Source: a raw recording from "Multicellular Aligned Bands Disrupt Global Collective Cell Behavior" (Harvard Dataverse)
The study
The authors confine primary pig aortic valve interstitial cells to circular collagen islands microcontact-printed on soft (~20 kPa) polyacrylamide gels and study their collective behaviour over days in culture. The cell type is inferred from the paper; the files are unlabelled.

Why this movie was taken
It is one of several islands imaged about daily with calcium depleted by 1 mM EDTA from 24 or 48 h after seeding; untreated islands belong to a separate experiment. Calcium is needed for cadherin-based cell-cell adhesion (general knowledge). This island is in the 48 h group; EDTA is inferred to be added just after frame 1, so frame 1 would be before treatment and frames 2 and 3 during it. Grey is 20x phase contrast, with no fluorescent marker. The island is nominally 400 µm across; the field is 694 µm, 0.70 µm per pixel. There are only three frames: culture day 2 (0.0 h), day 3 (23.2 h) and day 4 (46.9 h). Single cells cannot be followed between frames. Focus, contrast and position vary between visits; frames are background-flattened but not registered.

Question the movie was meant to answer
What, if anything, changes in the shape, arrangement and coverage of cells on the island when calcium is depleted from 48 h after seeding?

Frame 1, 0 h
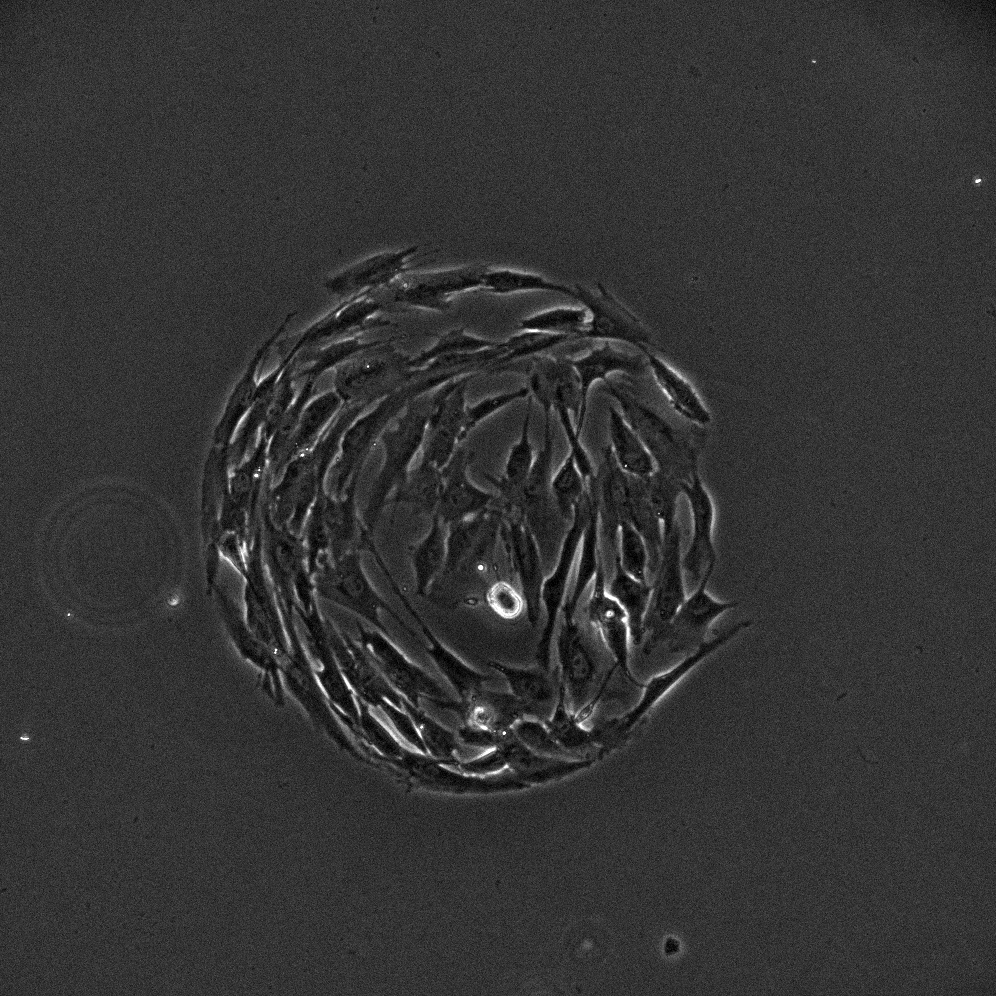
Valve interstitial cells are the fibroblast-like cells that maintain the aortic leaflet's matrix. Here they grip a collagen disc through integrins, pull on the soft gel with actomyosin, and can join neighbours through cadherins, whose extracellular domains need calcium to stay rigid and bind. In other confined spindle-cell cultures, a non-adhesive border and crowding steer cells parallel to the edge, and contacts pass that alignment and tension inward. Removing calcium with EDTA will probe how far the collective depends on those junctions. EDTA can also weaken integrin adhesion, which needs divalent cations, so a loss of cells would not by itself implicate cadherins.

Before treatment, the cells have already organised around the boundary. Long spindles curve along the rim, several cells deep on one flank, while a few tips project past the edge. The order does not extend across the disc: inner cells are shorter, some of them angular or thinly spread, and on the sparser flank many lie roughly parallel to one another. Open gaps remain, so this is not yet a closed sheet. Many cells touch or overlap, but phase contrast cannot show whether cadherin junctions hold them. One bright, rounded cell in the interior could be dividing or loosely attached; most others are well spread.

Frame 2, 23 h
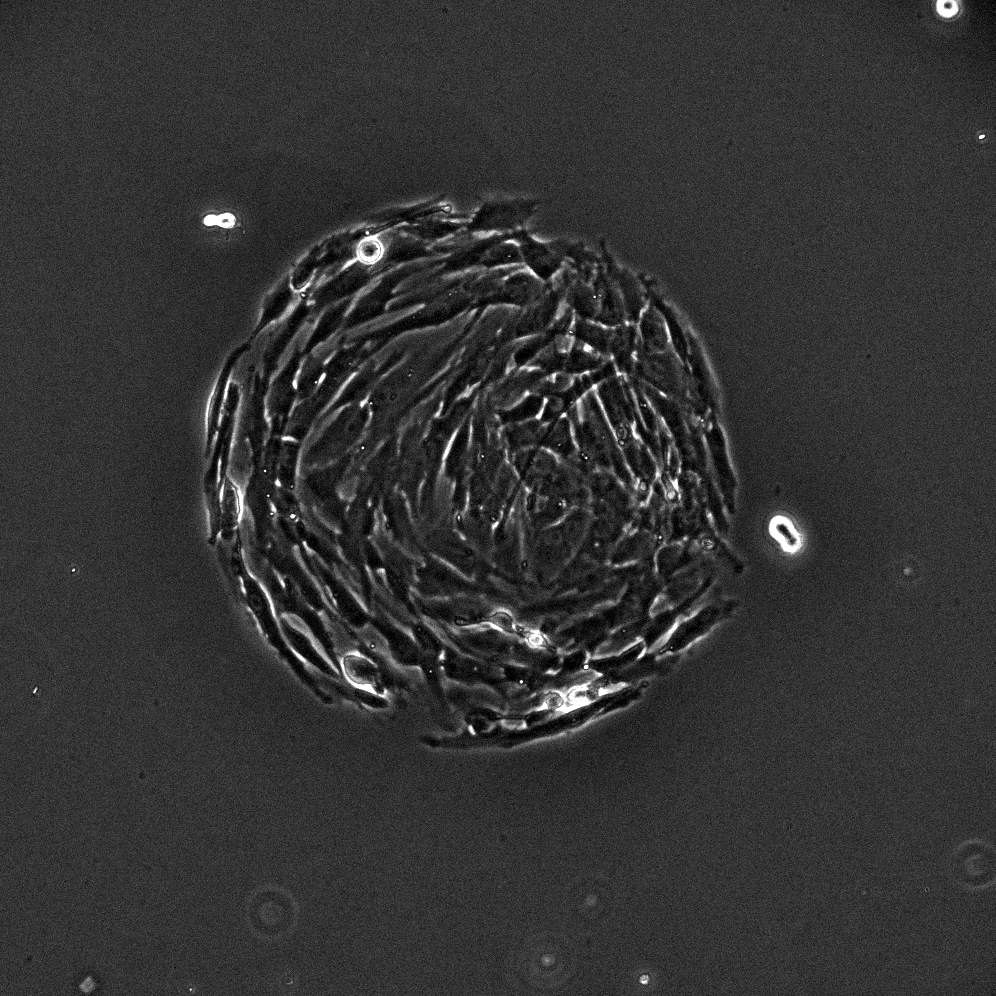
Despite a day of presumed calcium depletion, the valve cells have filled in the island rather than scattered. The bare-looking share of the disc falls from roughly 16% to 6%. Narrow, tightly apposed cells now pack the formerly sparse flank, while broad, thinly spread cells cover much of the middle. Division, spreading and inward migration could all contribute, but images a day apart cannot separate them.

The rim cells remain elongated along the boundary, so edge guidance persists, and curved arrays now reach further inward. The central cells share little direction, and one long, thin process appears to cross over them, so some cells overlap rather than simply abut. At the lower rim a notch separates neighbouring cells, and a few bright, rounded cells sit on or beside the island, suggesting local detachment or, for some, division.

Integrin adhesion is evidently still sufficient to hold most cells. Close packing does not show that cadherin junctions survive: crowding alone could maintain it, and 1 mM EDTA may leave some free calcium in standard medium. Without an untreated island, the filling cannot be credited to EDTA.

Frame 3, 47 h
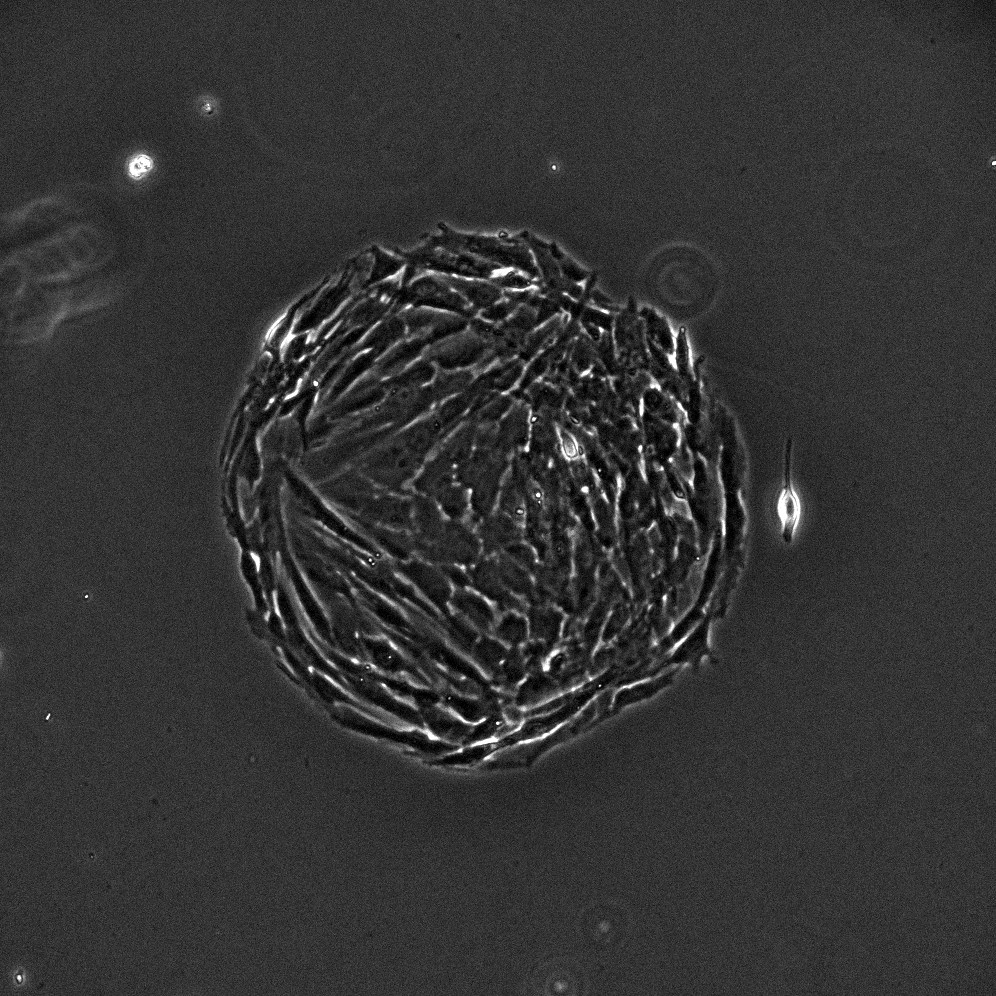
Through a second day of presumed calcium depletion, the valve cells keep the island covered and reorganise their alignment. Elongated cells still line most of the rim, but on one flank the curved arrays inside it have given way to two straighter bundles that converge at a point near the edge, one running toward the lower rim and the other toward the upper rim. This makes a new comet-like defect in the cells' orientation, with an opposite, three-armed one just inward of it. The two comet-like defects already present toward the upper and lower rim remain. Between the bundles, central cells are polygonal and closely apposed, with little shared direction.

Such defects are expected where crowded spindle cells must also follow a circular edge, and a new one can appear only with a partner of opposite sign. Mutual alignment by packing could produce the pair, as could actomyosin tension passed between cells or through matrix; phase contrast cannot tell these apart.

The lower notch has closed and the bright cells there are gone, so the local detachment suspected earlier did not spread. Short tips point outward along the upper rim, but the outline as a whole is smoother than a day before and the island's diameter is nearly unchanged at about 390 µm, so there is no wholesale retraction. Residual calcium or surviving junctions remain possible.

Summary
Valve interstitial cells hold the collagen disc through integrins and pull on the soft gel with actomyosin. The non-adhesive border and crowding probably guide their alignment, with cadherin contacts possibly coupling neighbours. At 0 h, before presumed EDTA addition, long spindles already followed the rim, while inner cells were less ordered and separated by open gaps. By 23 h the cells had closed most of those gaps: the bare-looking share of the disc fell from roughly 16% to 6%. Curved arrays reached further inward, broad, thin cells covered the middle, and the lower rim was notched, with bright, rounded cells nearby. By 47 h the notch had closed and coverage remained nearly complete. Straight bundles converging on one flank had partly replaced the curved arrays, adding a new pair of orientation defects, and central cells were polygonal. The rim carried short outward tips along its upper part but was smoother overall. The island kept nearly the same diameter throughout, about 390 µm, so adhesion outweighed any retraction. Division, spreading and migration could each have filled the island, but frames a day apart cannot separate them.

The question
This movie answers the question partly. It shows what changed during presumed calcium depletion, but not what depletion caused. Between 0 and 23 h, coverage rose and inner cells became tightly packed. Between 23 and 47 h, the cells kept that coverage, closed the rim notch and reorganised part of the curved order into converging straight bundles. Rim alignment mostly persisted, and the cells neither scattered nor retracted as a group.

Other treated islands show that this outcome is not general. Of three others in the 48 h group, two lost most of their coverage and drew into crescents, bands or mounds, and one kept wide gaps between its rim strand and inner sheet. All three already had open gaps at the edge before treatment. Two islands treated from 24 h stayed spread and then thinned to separate spindles without drawing together. In confined rat embryonic fibroblasts, drawing together needs both contractility and cell-cell adhesion (PMC8478414), so the timing contrast could mean that contacts made before 48 h still transmit tension, but differing cell numbers could also explain it. With one pre-treatment frame, no untreated island and unconfirmed treatment timing, growth and crowding could explain the changes here. Nor is there a measure of free calcium or cadherin, so persistent packing does not show that junctions are dispensable.

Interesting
1. At 47 h, straight bundles meet at an angle on one flank, forming a comet-like orientation defect with an opposite partner just inward; neither was there at 23 h. The pattern is clear, but whether packing or tension made it is uncertain. Hourly imaging, traction-force microscopy and low-dose blebbistatin, compared with untreated islands, would test whether it needs contractility.

2. The rim notch at 23 h is gone at 47 h. The cells may retain enough migration or division to repair their edge under depletion. The closure is clear, though its route is not. Nuclear tracking with EdU labelling, with and without EDTA, would separate the routes.

3. At 47 h, some cells at the upper rim point short tips outward while most rim cells elsewhere stay parallel to it. Edge guidance is probably not newly failing there, because part of this upper rim was already the least aligned before treatment and has not become less so. A lasting flaw in the printed edge, or the defect beside it, may be responsible. I am moderately sure of the orientation and unsure of the cause. Labelled collagen, paxillin and N-cadherin staining, and calcium restoration would help discriminate.

